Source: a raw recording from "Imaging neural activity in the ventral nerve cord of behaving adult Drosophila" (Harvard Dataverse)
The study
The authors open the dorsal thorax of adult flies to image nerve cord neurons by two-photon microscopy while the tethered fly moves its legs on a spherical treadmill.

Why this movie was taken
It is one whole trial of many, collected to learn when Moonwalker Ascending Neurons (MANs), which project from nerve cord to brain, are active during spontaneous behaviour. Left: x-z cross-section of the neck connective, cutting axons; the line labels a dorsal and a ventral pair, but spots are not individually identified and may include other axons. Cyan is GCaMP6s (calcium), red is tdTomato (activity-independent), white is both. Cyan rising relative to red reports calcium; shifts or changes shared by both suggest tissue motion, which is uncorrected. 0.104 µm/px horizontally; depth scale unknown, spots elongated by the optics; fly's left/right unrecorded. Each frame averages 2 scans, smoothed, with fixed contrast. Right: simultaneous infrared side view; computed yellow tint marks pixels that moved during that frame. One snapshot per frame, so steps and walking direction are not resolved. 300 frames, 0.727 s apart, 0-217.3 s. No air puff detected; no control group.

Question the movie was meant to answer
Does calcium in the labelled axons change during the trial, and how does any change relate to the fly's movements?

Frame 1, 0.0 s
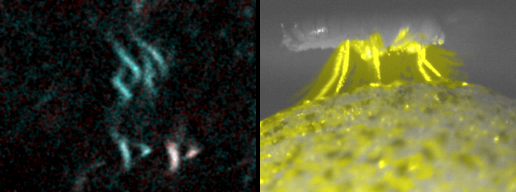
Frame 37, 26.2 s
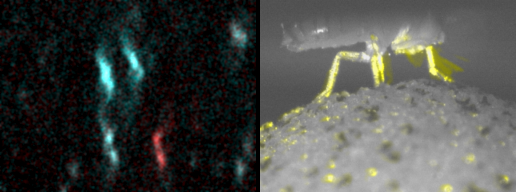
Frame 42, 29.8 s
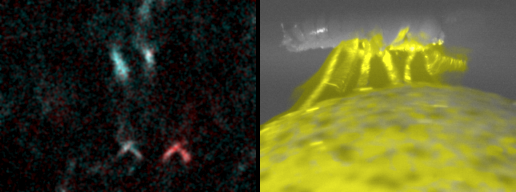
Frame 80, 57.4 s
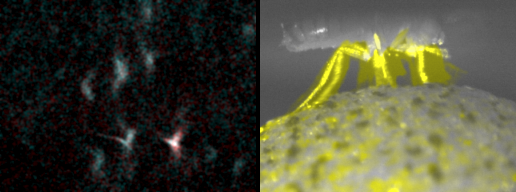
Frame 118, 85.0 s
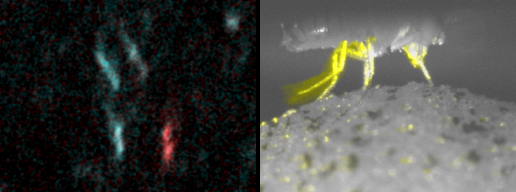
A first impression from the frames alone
Two labelled axon pairs in one driver line carry different signals: the ventral pair follows recent movement, the dorsal pair does not. Seen: tdTomato dominates the dorsal pair at 5.8-18.2, 37.1-42.9 and 121.4-123.5 s in vigorous movement, while the tdTomato-rich ventral axon is near balance or gaining GCaMP6s. At 49.4 and 61.8 s the pattern reverses, with the ball almost still. Across the trial the dorsal axons rise and fall together (0.96). The ventral axons track ball movement over the preceding seconds (0.85 and 0.71) and the dorsal pair does not (0.13). Shared displacement or common arousal cannot give opposite ratio changes in the same frame. Inference: the pairs are different cell types or receive different inputs, so averaging them as 'MANs' would hide two messages to the brain. Caveat: other trials and flies did not all show this split.

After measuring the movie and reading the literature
Two axon pairs can respond differently to movement
In one recording from one fly, the lower pair of labelled axons running from the nerve cord toward the brain was raised in all 58 moments when the fly kept moving but the upper pair stayed at its resting level; the upper pair did follow movement in the second half of that recording and in two others, so it does not simply ignore movement.

The claim needed tests of push-down behaviour and cell identity that cannot be run on these images, and one test that could be run went partly against it: the dorsal axons ignore movement only in the first half of this trial (r=-0.05), then follow it (0.65), while the ventral axons follow it throughout (0.81, 0.85).

What is seen is still real. The moonwalker ascending line labels four axons in the neck. The two dorsal ones rise and fall as one (r=0.96), as published. The ventral GCaMP6s/tdTomato ratio follows recent ball movement (r=0.80 with a 4 s filter) and is 3.4 times higher in sustained movement than rest, against 1.1 times for the dorsal pair. In 58 of 89 sustained-movement frames, spread over 7 of 11 bouts, dorsal axons sat at their resting level; ventral axons were above theirs in all 58 (shift p=0.004).

The averaging of two scans smears moving axons and the fixed contrast clips dark and bright pixels, but neither produced this: controlling for smear and red brightness leaves ventral at 0.80, a higher black level changes nothing, and two other bright spots do not follow movement. The ratio is almost unrelated to image displacement.

It repeats poorly as a pair-level split: 4 of 5 frames in another trial of the same fly, where the dorsal pair is rarely low during movement, and 6 of 42 in fly 5, neither above chance. In fly 5 the left ventral axon alone shows it in 42 of 42 frames, but I chose that axon after looking. Ventral activity was higher in walking than rest in both testable trials, and so was dorsal activity. The fourth movie has too little rest to test.

The best account is that dorsal axons respond to a subset of movements. The source paper links dMANs to pushing down with all six legs, and a later screen lists MANs as encoding pushing and backward walking more than forward walking. A slow change of state in the dorsal pair is a serious rival. The ventral axons are not one unit: left and right correlate at 0.59 here, 0.15 once movement is removed, and 0.09 in fly 5. A memory of movement is not shown, since GCaMP6s itself decays slowly.

The source paper names the ventral pair but analysed only the dorsal one. What is left as new is narrow: in one trial of one fly, an unanalysed ventral pair carried a movement signal while its dorsal neighbours were silent.

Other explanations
(1) One shared movement drive with different thresholds, gain or a slow state change in the dorsal pair: for, dorsal r goes from -0.05 to 0.65 within the trial, both fall in long rest, D-V r is 0.32-0.46 in every trial; against, ventral stays high through 21 s with dorsal at floor, and dorsal is high in some still frames. 0.25.
(2) Tissue motion, smear, averaging or display clipping: against, partial r given smear area and red brightness is unchanged (ventral 0.80, dorsal 0.26), raising the black level by 0.05-0.1 leaves 0.79-0.80, two other bright spots show r -0.21 and 0.00, and the correlation is in green. 0.04.
(3) Spill from dorsal glow into the ventral region: possible for left ventral (r 0.47 with left dorsal), not right (0.18 with right dorsal). 0.03.
(4) Chance bout structure in a single trial: ventral shift p=0.004, but one trial and 7 bouts. 0.08.
(5) Ventral memory of movement: best tau 4 s here, 2.5-3 s elsewhere; not separable from GCaMP6s decay (half-time about 1 s in the paper). Not shown.

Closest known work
Nearest: PMC6197219 (opened): same data and line; dMAN synchrony and push-down encoding; ventral axons left out. Left as new: the ventral axons' relation to movement and its dissociation from dMANs in one trial.
PMC10076225 (opened in passages): 2023 screen including MAN-spGal4 (same VT50660-AD; VT14014-DBD, OpGCaMP6f); MANs encode pushing and backward walking and, more weakly, forward walking; other ascending neurons encode walking; bilateral walk neurons synchronous, unilateral turn neurons asynchronous. No MAN dorsal-ventral split in the passages read; Extended Data Fig. 7 not viewable and may plot separate regions.
PMC12222017 (opened by word search): no MAN passage found.
PMC7710706 (not opened): circuits downstream of moonwalker descending neurons.
Bidaye et al. 2014 (known only through citation) introduced MANs.

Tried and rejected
Against my reading: dorsal r 0.65 in the second half here; pair-level count not above chance in 1609 (p=0.84) or fly5 (p=0.77); fly5 dorsal r equals ventral (0.49 vs 0.46); dorsal walk/rest 5.1x and 2.1x; 87 of 122 fly5 movement frames not above ventral rest level, and two fly5 rest bouts with ventral at 0.97 and 1.14; 28 of 155 in 1609; left ventral 46, not 58, of 58 in the main movie; fly3 ventral r 0.09.
Not diagnostic: leg tint, ball sharpness and posture in dorsal-high vs dorsal-low movement (|r| up to 0.36). Stop- and start-triggered averages have 2-6 events per trial; both pairs fall after stops.
Could not be run: push and walking-direction scoring, speed (tint saturates), axon identity, separate left/right ventral traces in 1609 (large sideways shifts). In fly5, air puffs and the right ventral axon leaving the frame may affect left/right independence.

